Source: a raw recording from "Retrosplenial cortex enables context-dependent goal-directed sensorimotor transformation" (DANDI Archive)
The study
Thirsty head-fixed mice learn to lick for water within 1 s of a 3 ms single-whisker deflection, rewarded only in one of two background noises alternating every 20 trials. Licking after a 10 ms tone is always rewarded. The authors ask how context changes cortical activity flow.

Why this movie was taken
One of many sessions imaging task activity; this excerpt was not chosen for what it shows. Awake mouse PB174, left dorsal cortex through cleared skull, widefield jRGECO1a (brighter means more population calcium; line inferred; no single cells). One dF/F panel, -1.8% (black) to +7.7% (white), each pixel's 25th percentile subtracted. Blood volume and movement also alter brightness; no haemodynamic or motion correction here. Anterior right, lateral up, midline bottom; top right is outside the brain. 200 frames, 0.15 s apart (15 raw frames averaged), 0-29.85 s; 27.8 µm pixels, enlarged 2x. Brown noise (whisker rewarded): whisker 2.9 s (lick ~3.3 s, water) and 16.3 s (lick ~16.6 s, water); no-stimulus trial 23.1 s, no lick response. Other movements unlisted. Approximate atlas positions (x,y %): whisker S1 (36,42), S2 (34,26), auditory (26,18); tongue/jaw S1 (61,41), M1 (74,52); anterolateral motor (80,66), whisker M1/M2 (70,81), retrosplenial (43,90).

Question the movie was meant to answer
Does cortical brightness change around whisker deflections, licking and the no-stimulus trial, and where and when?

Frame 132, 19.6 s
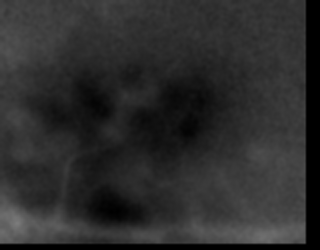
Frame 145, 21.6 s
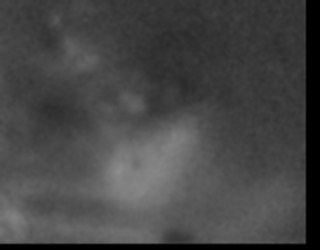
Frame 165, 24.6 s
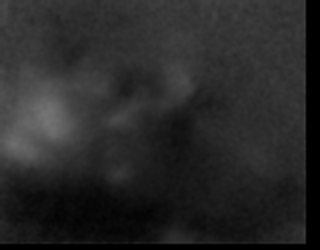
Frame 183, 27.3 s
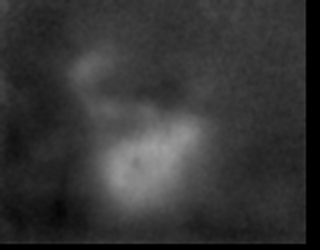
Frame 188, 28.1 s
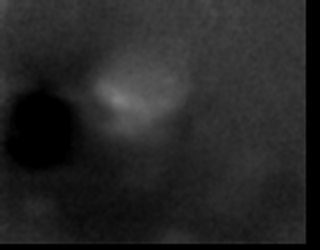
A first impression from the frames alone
Round, sharply bounded silent hole opens twice in visual cortex within a few frames, just after local activity. Seen: at 20.4 s and again at 28.1 s a compact disc of posterior cortex falls below the display floor while its neighbours stay near baseline. The first opens after an active visual period, reopens after a one-frame lift at 20.1 s, and clears by about 20.7 s. The second opens inside an active patch at 27.9 s and recovers slowly. Known: arousal can depolarise and then hyperpolarise mouse visual cortex, and blood-volume changes usually take longer than one or two 0.15 s frames. Inference: a whole territory may enter a synchronous down-like state, perhaps after arousal ends, or after a blink, eye movement or light change. Clipping hides the true depth and probably exaggerates the edge. No listed event explains it.

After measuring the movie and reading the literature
Visual cortex repeatedly dims in brief, local drops
In all five short calcium recordings from four awake mice, the patch of cortex that probably handles vision dropped suddenly below its usual brightness, 17 times in all and for between one frame and about 1.6 seconds, more deeply than the cortex around it, which often dimmed too; the single calcium-insensitive control recording showed none.

What is missing comes first. Nothing here records spikes, eyelids, pupil or whiskers, and the frames are 0.15 s averages with a display floor. Cause is therefore inferred, and 'silent' cannot be shown.

What is seen. Twice in the clip the posterior-lateral patch where V1 should lie drops to the floor, with a final fall within one frame. At 19.95 s it drops, half lifts for one frame and clears by about 20.7 s. At 28.05 s it drops by at least 2.2% while the surrounding ring falls 0.14%. Light outside the brain is unchanged. The neat rim is partly display clipping.

It repeats: 17 onsets in 5 of 5 calcium movies from four mice, 82 of 1000 frames, and none in the one tdTomato movie. A fall of more than 1% within a frame starts 16 of 17. The surround falls less than half as much in 15 of 17, and the rest of the field less than a third as much in 17 of 17. Averaging and baseline subtraction could alter depth and apparent reopening, but could not make a local fall of this kind.

What counts against a dramatic reading. The surround also fell by at least 0.5% in 11 of 17. The barrel field was lower than usual during holes in 4 of 5 movies. The V1-minus-surround signal is nearly symmetric, so the holes may be the deep end of normal fluctuation rather than a switch; clipping blunts that test. Reopenings occur in 6 of 17 and fast alternation inside bouts in 2 of 5 movies, so a rhythm is not general. Prior activity is higher on average (rank 0.66, p=0.014), but the second main event lacks it. Similar, fewer events occur in somatosensory sites. The control is one mouse without licking, and its contrast with the others is in absolute size, not in relative variability.

Best reading. I infer a collective fall in V1 activity, a trough of ongoing low-frequency fluctuation. Speed argues against blood; locality and steady outside light argue against motion. A blink, eye movement or post-arousal suppression remains possible.

Print. Jacobs et al. (PMC7758730) already tie quiet-period V1 widefield calcium fluctuations to local spiking, and White et al. (PMC12894671) show spontaneous V1 bouts near 5 Hz by voltage imaging. The source-paper passages I read average trials and do not mention these events. What is left is single-event maps of V1-centred troughs during a non-visual task: a new case of a known kind. The authors' 100 Hz movies aligned to their pupil and face video would decide it.

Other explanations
1. Visual input change (blink, saccade, light). For: centred on probable visual cortex, sudden. Against: no listed cue; similar dark events by the same criterion in whisker S1 (5 onsets, 3 movies) and tongue/jaw S1 (5 onsets, 4 movies). Test needed: eye video; not runnable. About 15%.
2. Arousal or movement followed by V1 hyperpolarisation. For: pooled prior level p=0.014; the longest event follows seconds of high V1 signal. Against: main event 2 has no high prior level; published filters are slow. Test needed: pupil and movement alignment; not runnable. About 20% as the main driver; overlaps the best explanation.
3. Blood volume. For: no haemodynamic correction; other cortex also dims in 4 of 5 movies. Against: falls above 1% per frame in 16 of 17 and fast recoveries; absent in the tdTomato clip. It may add a slow component. Below 5% as main cause.
4. Head motion or illumination. Against: stable outside-brain level in hole frames, local and same place in 4 mice. About 1%.
5. Processing. Averaging 15 frames can only blur or alias, not create, such a fall; it can make a fast rhythm look like holes and reopenings. Percentile subtraction shifts the zero for each pixel, so 'below baseline' is relative and not silence. Clipping makes the flat interior and sharpens the rim: 9 of 17 events reach the floor. The 30 s excerpt limits rates. The fall itself is not produced by these steps.

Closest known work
Nearest: PMC7758730 (opened in passages; Jacobs et al. 2020). Same: mouse widefield calcium, strong low-frequency V1 fluctuations in quiet pre-trial periods, tied to local spiking (muscimol cut 3-6 Hz power to 18.7%). Differs: reports band power and stresses global state; no event-by-event dark patches in the passages read. What is left as new: single-event maps showing V1-centred troughs deeper than the surround in a tactile/auditory task.
PMC12894671 (opened in passages): cortex-wide voltage imaging, spontaneous 5-Hz V1 bouts (median 480-540 ms), with retrosplenial bouts; evoked cycles depolarise then hyperpolarise the V1 population. Differs: voltage, rhythm shown, visual and drug experiments.
PMC5883328 (opened in passages): arousal depolarises then hyperpolarises V1; slow filters.
PMC4686423 (opened in passages): thalamic reticular stimulation gives local slow waves and OFF periods; induced.
PMC6510533 (opened in passages): ongoing activity mostly bilateral, less so in monocular V1.
PMC8018737 (opened in passages): familiarity-evoked 5-Hz V1 oscillation; cites Einstein et al. 2017 on 3-5 Hz Vm oscillations, which I did not open.
PMC12632314: abstract opening only.

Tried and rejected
Withdrawn after recounting: 'alone', 'silent' and 'neighbours active'. The barrel field was near its usual level in hole frames only in the main movie (0.67 vs 0.63%), and lower in the other four (-0.78 vs 0.88; -0.54 vs 1.32; 0.13 vs 0.79; 0.14 vs 0.59). The bright barrel-field spot beside the hole at main frames 187-189 is an example, not a rule.
Withdrawn: alternation raised in all movies (a check included onset and offset); the interior-only count supports 2 of 5.
V1 had the most events of eight test sites (17 onsets; next 5 and 5), but the disc and ring were sized for the V1 holes, which biases this; smaller areas may be missed.
Blob detector relative to field median was too permissive. A box-contrast scan picked S1 beside bright lick responses. True depth is not recoverable.
tdTomato is a weak control: one mouse, no licking; in units of its own SD its deepest V1 trough (z -2.07) resembles the calcium clips (-1.81 to -2.82), so the contrast is in absolute size only.

